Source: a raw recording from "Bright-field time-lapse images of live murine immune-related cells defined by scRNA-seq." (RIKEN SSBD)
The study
Single live mouse cells were filmed in bright field (Nikon Ti2-E, 20x objective), then isolated by an automated cell picker and profiled by single-cell RNA sequencing, which gave each cell its type. One set covers three cell lines (T cell, leukemia, hematopoietic progenitor); the other covers primary peripheral blood mononuclear cells (CD4+ T, CD8+ T and B cells).

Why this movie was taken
It is one of many single-cell recordings in a collection pairing label-free movies with a sequencing-based identity. It shows one primary CD4+ T cell. No treatment, stimulus or control is recorded; medium, temperature and substrate are unknown. There is no fluorescent marker: grey level is optical contrast and depends on focus. Single panel, one focal plane, 30 frames 1 min apart (0 to 29 min). The field is a 32 x 32 µm crop, enlarged 4x (bicubic) from 100 x 100 pixels to 0.08 µm per pixel, so fine detail is limited. Contrast is fixed; no frames were dropped or averaged. The crop appears to be re-centred on the cell in each frame (inferred), so travel across the dish cannot be read.

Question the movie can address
What, if anything, changes in the cell's outline, size, internal texture and optical contrast over 29 min?

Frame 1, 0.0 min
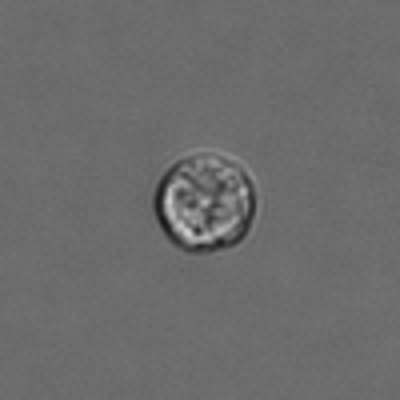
This CD4+ T cell, a helper lymphocyte taken from mouse blood, is at rest or close to it: it is nearly round, about 8 µm across including its edge fringe, with no leading lamellipodium or trailing uropod. Circulating T cells typically hold this shape through a contractile actin-myosin cortex under the membrane, tied to it by ERM proteins, while ion pumps and channels set cell volume. Chemokine or antigen-receptor signals can break that symmetry within minutes, driving crawling or spreading. No such stimulus is recorded here, so the movie probes baseline behaviour: whether the cell keeps its shape and volume, polarises, blebs or deteriorates.

In a resting T cell the nucleus fills most of the volume, leaving a thin shell of cytoplasm with few mitochondria. The coarse mottling across this cell is therefore probably mostly condensed chromatin, overlaid by some organelles and surface folds, though bright field cannot separate them. A bright arc inside the dark rim may trace the nuclear edge, or be partly a focus fringe. It pulls away from the rim on one lower flank, perhaps marking a thicker pocket of cytoplasm beside a slight dent in the outline. The continuous, sharply refractive border suggests an intact membrane, without proving viability.

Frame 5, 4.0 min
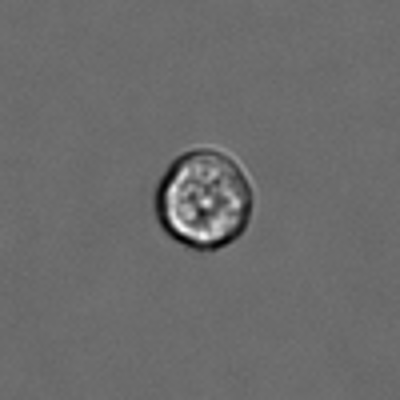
The T cell is carried along while its surface keeps reshaping, without polarising. Against the stationary background it covers about 22 µm in 4 min, lower end leading, yet shows no front or tail. Naive human CD4+ T cells that crawl after CCL21 are polarised and reach about 14 µm/min [PMC10562802], so drifting or rolling with the medium is likelier here, though stage movement cannot be excluded. The dent and pocket have gone by 1 min, when a shallow shoulder edged by a notch stands out on the opposite upper flank. By 2 min the outline is smooth, then turns gently angular by 4 min. A soft cortex with locally varying actin assembly and myosin tension could let small bulges form and be pulled back within about a minute, but an uneven cell rolling as it travels fits equally well.

The internal mottling rearranges so much each minute that no patch can be followed reliably. Whole-cell rotation or a changing focal plane explains this more easily than rapid chromatin remodelling. The cell stays about 8 µm across, so there is no clear volume change; its darker rim could reflect rounding up or focus.

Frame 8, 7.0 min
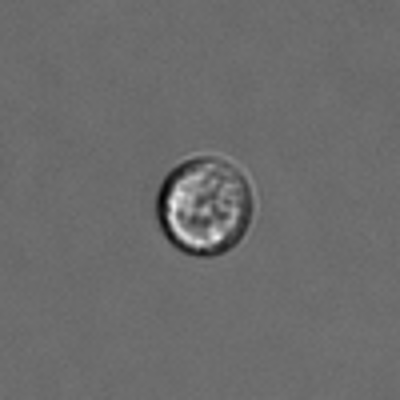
The T cell again makes a small, short-lived bulge and takes it back, so its cortex seems to keep yielding locally without settling on a front. The angular outline of 4 min has smoothed by 5 min. At 6 min a low, pale cap with little texture stands out at the upper pole, set off by a flattened flank, and by 7 min the contour is a smooth, slightly elongated oval. The cap is probably a cytoplasm-filled bulge over the nucleus. Blebs in other cells are pushed out by pressure and retracted by actomyosin over about this time, but a ruffle, or an uneven cell rolling, would also fit.

At 7 min the wider grey band lies along the opposite, lower flank, as if the nucleus sat off-centre, by cell rotation or cytoplasmic flow. The dark-to-bright shading across the cell keeps its direction, suggesting optics rather than polarity. Width stays near 8 µm, so swelling or shrinkage is not evident.

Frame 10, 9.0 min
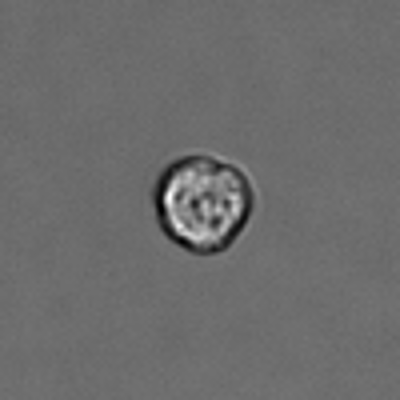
The T cell's outline now deforms in several places at once, where earlier notes mostly described one bulge at a time. The smooth oval of 7 min has a flattened flank and a blunt upper corner by 8 min. A minute later a sharp notch sets off a low lobe on the upper flank, while the lower end narrows to a blunt bump between two straightened sides. The dark rim dips inward at the notch, so the surface is probably folded there, either pinched by local actomyosin tension or left as a cleft between two bulges. The cell moves another 11 µm in the same direction over these two minutes, so it may also be rolling and bringing existing folds into profile; the outline alone cannot tell this from active reshaping. No single front has emerged.

The wide grey band of 7 min is gone by 8 min, so any off-centre nucleus was brief. Several compact dark spots stand out at 9 min; they may be chromocentres, the clumped heterochromatin typical of mouse nuclei, or organelles, and focus affects their contrast. Width remains near 8 µm.

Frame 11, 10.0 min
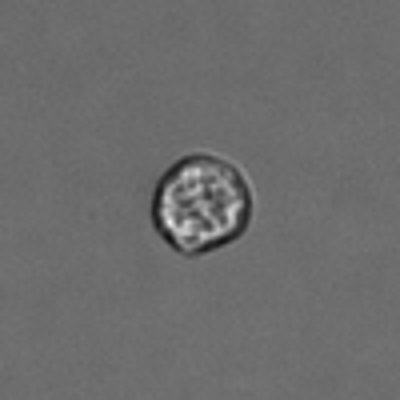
The T cell has released the fold on its upper flank and now draws its lower end into a single blunt corner, so the surface deformation is concentrated in one place again. The notch of 9 min has smoothed out within a minute, which suits a temporary cortical pinch or cleft better than a fixed fold, though rolling could also hide it. The low bump has sharpened and lies further round the lower edge, between two straightened flanks. Cytoplasm probably fills this corner, since pale material reaches into it and the dark rim thins at its tip. Local actin-driven protrusion or pressure behind a weakened patch of cortex would fit. A tether to the dish is less likely: the corner lies on the side facing the cell's travel, whereas an attachment should draw out the trailing side. One frame cannot establish a front or a uropod.

The compact spots have given way to broader dark patches split by pale streaks. Chromocentres would not reorganise so fast, so rotation or focus must contribute if those spots were chromatin. Width, still about 8 µm, shows no clear volume change.

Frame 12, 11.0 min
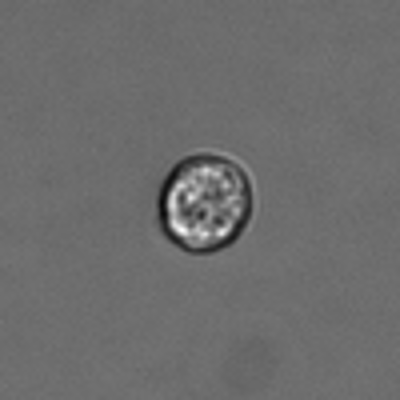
The T cell takes back most of its lower corner within a minute, so this protrusion was no more a lasting front or uropod than the earlier ones. The tip has blunted into a low, rounded bulge with a shallow dent beside it, and a pale, smooth pocket remains inside, probably cytoplasm not yet fully drawn back. The dark rim now runs evenly round the tip. Cortical actin reassembling under the membrane and contracting with myosin would fit, as blebs in other cells retract over 1 to 2 min [PMC4632591]; rim contrast cannot show actin, and rolling could also flatten the profile. The cell advances about 5.5 µm, as in the minute before, without the jump that release of a taut attachment might give.

The cell is now a slightly elongated oval, about half a micrometre narrower across but similar in length. That could be a shape change in depth rather than volume loss. Compact dark spots are back, much as at 9 min, which suits lasting structures such as chromocentres turning in and out of focus, though their identity cannot be traced.

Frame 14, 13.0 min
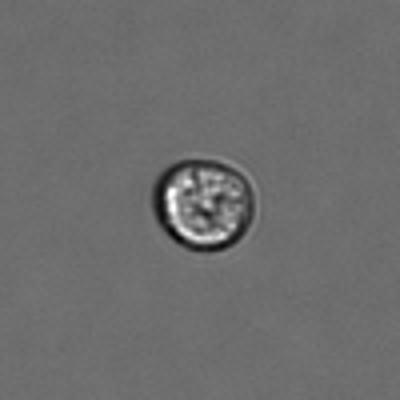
The T cell finishes absorbing its lower bulge, then swaps its long and short axes while keeping nearly the same projected size. The lower end is smoothly rounded by 12 min, when the opposite upper end looks fuller beside a flattened flank, with a greyer zone beneath its edge. That fullness is gone by 13 min and the upper flank slopes gently instead. The cell then measures about 8 by 7.5 µm, with the longer side now lying across the former long axis. The narrowing at 11 min was therefore a shape change or turn, not lasting volume loss.

Shifting cortical tension could push cytoplasm from one side to another at constant volume; an oval cell simply turning would also fit, and would explain why the internal patches rearrange again. The darker rim and more continuous bright arc inside it could mean steeper, rounder sides, but a small focus change would do the same. No stable front has formed.

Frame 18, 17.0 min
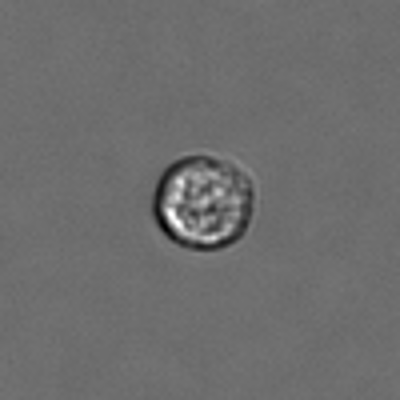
The T cell makes its strongest elongation so far, then rounds up and starts a new deformation on the upper flank. It is rounder by 14 min. At 15 min it stretches obliquely to about 8.6 by 7.3 µm, with a blunt lower corner beside a straight flank, a pale interior and a thinned rim at the tip, much as at 10 min; it is smoothly round again at 16 min. The repeat could mark a soft patch of cortex. A recurring attachment is unlikely, because the cell has moved about 31 µm since 10 min, and if it rolls the same place need not be the same membrane.

At 17 min a low, mottled grey lobe swells on the upper flank behind a small notch. The dark rim fades over it while the outer fringe continues, so a thin bulge or ruffle is likelier than membrane rupture; tilt or focus could add to the fading. At about 8 by 7.7 µm, the cell shows no lasting size change. The continued switching between sites fits local cortical fluctuation, or an uneven cell turning as it travels, better than stable polarity.

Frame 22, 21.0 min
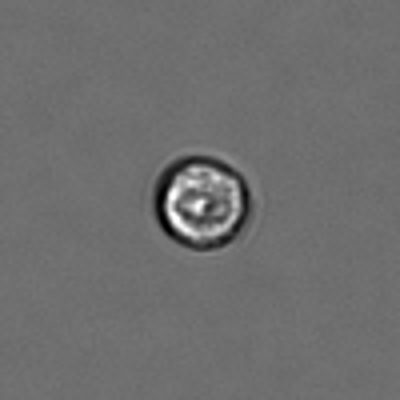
The T cell shows bulges in new places and then rounds up, as though its cortex yields locally and then regains tension, or as though rolling turns different sides into profile. By 18 min the upper lobe has gone and a pointed corner stands out on the opposite flank. A mottled pocket fills this corner while the bright inner arc keeps its round curve, which supports that arc being the nuclear edge, with displaced cytoplasm outside it. At 19 min that corner has largely gone; the upper pole is peaked, the outline polygonal and the rim paler, as if the cell were flatter or tilted. This peak is on the trailing side of the travel, unlike the earlier lower corners on the leading side, so the bulges keep no fixed relation to the direction of movement.

The cell becomes a smooth oval by 20 min and is compact at 21 min, about 7.6 µm each way, with only a slight corner. Renewed actomyosin tension would probably round it this way, but rolling could contribute. The thicker rim, brighter ring and coarser interior also fit a focus shift, so the small loss of width does not establish volume loss.

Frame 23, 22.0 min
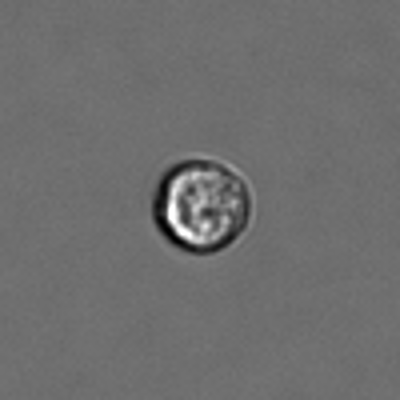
The T cell's rounding at 21 min does not last. Within a minute it yields again along its upper flank and the side next to it, forming a broad, low bulge. The dark rim thins there, mottled material reaches almost to the edge, and the outer fringe brightens but stays unbroken, much as at 17 min, so the membrane is probably intact over a shallow, sloping edge. Lower down that side, the bright inner arc curves away from the rim and leaves a grey pocket outside it. If the arc traces the nuclear edge, cytoplasm has collected on this side, with the nucleus pressed toward the other.

Locally weakened cortex filling under pressure would fit, as would a ruffle. The rim on the far side is unchanged, so a uniform focus shift is a poor explanation, though a tilt or roll of the cell would do; the far rim is usually the darker one because the image is shaded from one side. The outline is redistributed rather than enlarged: it still covers the same area as at 21 min, so this frame does not yet show whether the compaction was a focus effect or a real loss of volume.

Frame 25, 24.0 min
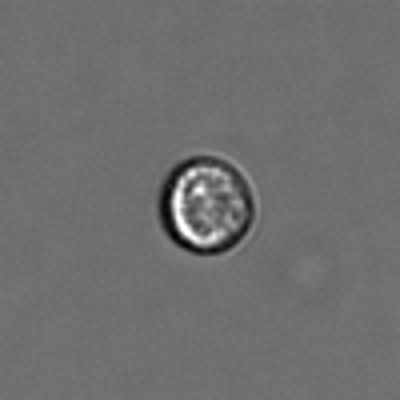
The T cell takes back the broad bulge on its upper flank within a minute and ends as a smooth oval, so this deformation, too, was temporary. By 23 min the dark rim is thick again where it had thinned, supporting a shallow bulge over an intact membrane. The cell is then oblique, with a blunt corner further along the same side and pale, mottled material reaching into it, while the bright inner arc is briefly broken on the opposite side. By 24 min that corner has subsided to a slight angle and the arc there is continuous. The outline regains about 5% in area at 23 min and keeps most of it, so the compact look at 21 to 22 min was not lasting volume loss.

Cortical actomyosin could have restored tension and pushed cytoplasm back from the bulge; a rolling cell could also hide it. The cell now travels about 10 µm a minute, against about 6 before 20 min, still the same way and with no stable front, as expected if it is carried by moving medium. The long axis runs from upper to lower pole, about 8 by 7.5 µm, and the internal patches rearrange again.

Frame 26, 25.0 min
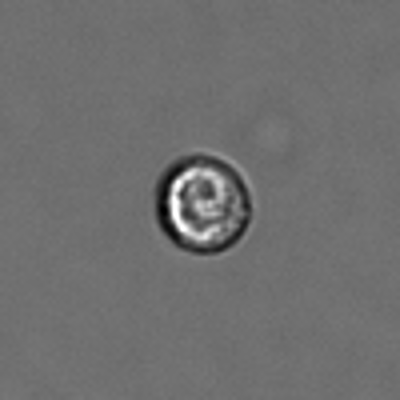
The T cell holds its outline this minute while its interior rearranges, so the contents, or the face they present, can change without a new bulge. It remains a slightly upright oval, about 8 by 7.6 µm, with only a faint corner on the flank that bulged at 22 to 23 min. It also makes its longest move so far, about 11 µm, so its travel needs no visible shape change, which favours passive carriage over crawling. Along the bulging flank the bright inner arc now turns inward, leaving a crescent of fine grey granules beneath the rim. If the arc traces the nuclear edge, the nucleus sits off-centre and may be indented here, with cytoplasm and organelles such as mitochondria filling the space. In other T cells the centrosome and Golgi often lie beside such a nuclear dent.

The arc also curls round a dark patch about 1 µm wide, however, so part of it may be a surface fold or focus fringe instead. The patch could be a chromocentre, nucleolus, vacuole or surface dimple. A roll of the cell would explain the whole change at least as easily as nuclear movement. No front has formed.

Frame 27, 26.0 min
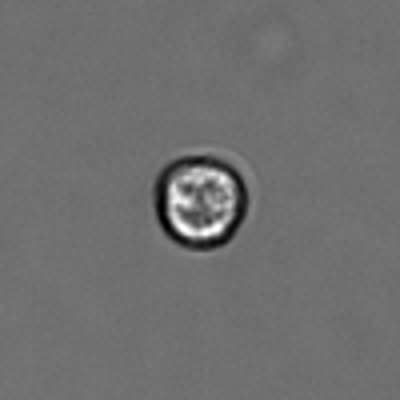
The T cell rounds up and tightens again, much as at 21 min, probably as cortical actomyosin tension recovers across its surface. The upright oval of 25 min has shortened to about 7.6 µm each way, with only a short flattened stretch and slight dent on the lower flank. The granular crescent has gone: the bright inner band now follows the rim around most of the cell. The curl around the dark patch has also gone, giving way to several broader patches. A lasting nuclear indentation therefore looks less likely than a passing displacement, or a side view since lost as the cell rolled.

The rim is thicker nearly all round and a wide, faint fringe stands off the upper flank, so a focus shift probably contributes and the smaller outline does not establish volume loss. That fringe could conceivably be a very thin membrane sheet, but its smooth, textureless arc suits diffraction better. The cell still has no stable front.

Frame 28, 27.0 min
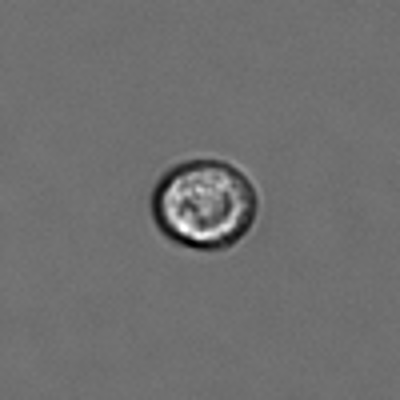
The T cell loosens again and stretches sideways into an oval of about 8.4 by 7.2 µm, from about 7.6 µm each way a minute earlier. Its long axis lies across the direction of travel, so this is not a crawling cell lengthening along its path. It seems to fill one flank broadly: a mottled grey crescent now separates the bright inner arc from the rim there, while the arc stays close to the edge on the opposite side. If the arc traces the nuclear edge, the nucleus sits off-centre and the crescent holds cytoplasm and organelles. Weakened cortical tension on that flank, letting pressure push cytoplasm in, would fit, but so would an uneven cell rolling or tilting to show a longer profile.

The outline covers about 5 to 6% more area, though slight flattening or the paler, thinner rim's focus change could account for this without swelling. The wide fringe of 26 min has given way to a narrow halo hugging the edge, which further favours diffraction over a membrane sheet. A small angle remains on the lower side of the filled flank, but a single frame of elongation does not establish polarity.

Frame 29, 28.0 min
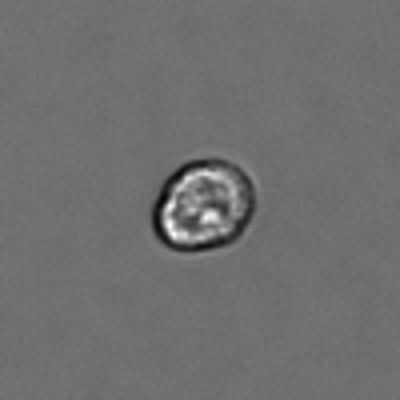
The T cell stays elongated for a second minute, but its long axis has turned oblique, to about 8.7 by 7.2 µm, the longest it has been. It now has two blunt ends, with a shallow dent on the upper flank facing a flattened lower side. Cortical actomyosin drawing in these two flanks could squeeze cytoplasm toward the ends, although a long cell turning or tilting would also shift the axis. The projected area is up by another 1 to 2% from 27 min but still within the range seen earlier, so it gives no good evidence of swelling.

The mottled crescent persists on the same side, shifted toward the upper end, with the bright inner arc still set well in from a thinned rim. That is longer than most earlier pockets lasted and suggests displaced cytoplasm beside an off-centre nucleus. It could be early polarisation, but the axis lies well off the direction of travel and neither end forms a clear lamellipodium or narrow uropod. A bright spot about 1 µm wide appears inside; it may be a vacuole, a surface dimple or fold, or a focusing effect.

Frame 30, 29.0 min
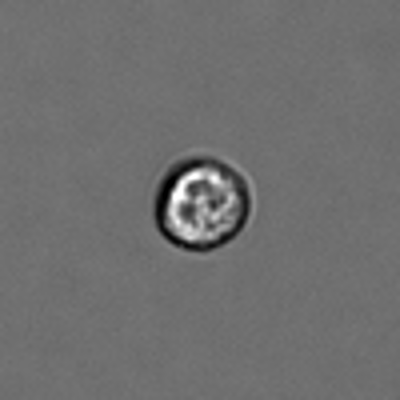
The T cell rounds up again, ending its two-minute elongation, so that stretch was not the start of stable polarity. The blunt ends and the shallow dent have gone, leaving an outline of about 7.6 µm each way with a flattened upper flank and a slight angle at the lower pole. Recovering cortical actomyosin tension would draw the ends in this way, though a long cell tipped toward the viewer would also look round. The mottled crescent has largely gone, and the 1 µm bright spot has disappeared among several dark patches, so a lasting vacuole is less likely than a fold, dimple or focusing effect. The thicker rim and wider fringe recall 26 min, so focus probably contributes.

Over 29 min, the cell repeatedly deforms and recovers without a lasting front, sustained swelling or visible membrane breakdown, while moving almost 200 µm in a nearly straight line. Its rim is about half as dark again in the last ten minutes as in the first ten, and its movement is faster; both would fit a cell lifting off the dish into faster flow and out of its first focal plane. This suits a live, soft cell carried by the medium, but label-free images of a possibly rolling cell cannot prove active contraction.

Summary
A CD4+ T cell is thought to hold its round shape through a thin actin-myosin cortex that resists internal pressure around a large nucleus. This cell starts nearly round, about 8 µm across, but its outline keeps deforming locally and recovering. A shoulder appears at 1 min, a pale cap at 6 min and a notch at 9 min, each smoothed within about a minute. A blunt lower corner forms at 10 min and is absorbed by 12 min; a similar one at 15 min, with the cell stretched to about 8.6 by 7.3 µm, is gone at 16 min. Bulges then move to the upper flank (17 and 22 min) and other sites (18 and 23 min). The cell is compact at 21 and 26 min, elongates to about 8.7 by 7.2 µm by 28 min, and rounds up again by 29 min. Throughout, it moves past the stationary background in one direction, almost 200 µm in all, at about 6 µm/min at first and 9 µm/min after 20 min. It does so without a lasting front or uropod, so drifting or rolling in the medium is likelier than crawling. Local weakening and recovery of cortical tension would explain the bulges, but an uneven cell rolling could produce much of the same.

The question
The movie answers it partly. Outline change is clear: compare the near-round cell at 0 min with the corner at 10 min, the stretch at 15 min, the compact shape at 21 min and the elongation at 27 to 28 min. Projected area averages about 5% less in the last ten minutes than in the first ten, but the frames with the darkest rims are the ones that look smallest, so this may be focus; depth and therefore volume are unknown. Texture changes nearly every minute and its patches become somewhat coarser late on, but rotation and focus prevent tracing it to structures. Optical contrast shows the one sustained trend: the rim is about half as dark again in the last ten minutes, and the interior more contrasted. The cell also moves faster then, so it may have risen into faster flow and changed focus; rounding cannot be excluded.

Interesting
1. The lower end bulges at 10 and again at 15 min. This could mark a weak cortical patch. A recurring attachment is unlikely, since the cell moved about 31 µm in between. I am confident of the shapes, but not that it is the same membrane. Film labelled F-actin and membrane every few seconds in three dimensions, with and without a myosin II inhibitor such as para-nitroblebbistatin: blebs should start with little F-actin, ruffles with plenty.

2. A mottled crescent repeatedly separates the bright inner arc from the rim (18, 22, 25 and 27 to 28 min). The nucleus may shift off-centre as cytoplasm gathers on one side. Confidence is low to moderate, since the arc may be optical. Label DNA, mitochondria and centrosome, and image in depth to separate nuclear movement from whole-cell rolling.

3. The cell travels in a straight line without polarising, and its elongation at 27 to 28 min lies off that line. Another CD4+ T cell in the collection drifts the same way in the image, while two others stay put, which points to flow, although stage movement is not excluded. Naive human CD4+ T cells exposed to CCL21 polarise, and crawl at about 14 µm/min when adherent or move at about 6 µm/min when not [PMC10562802], so speed alone does not settle it. I am confident of the displacement, less of its cause. Add inert beads of cell size: carried cells should move with them. Then compare cells with and without CCL21, using an F-actin or PIP3 reporter to see whether signal concentrates at one end.

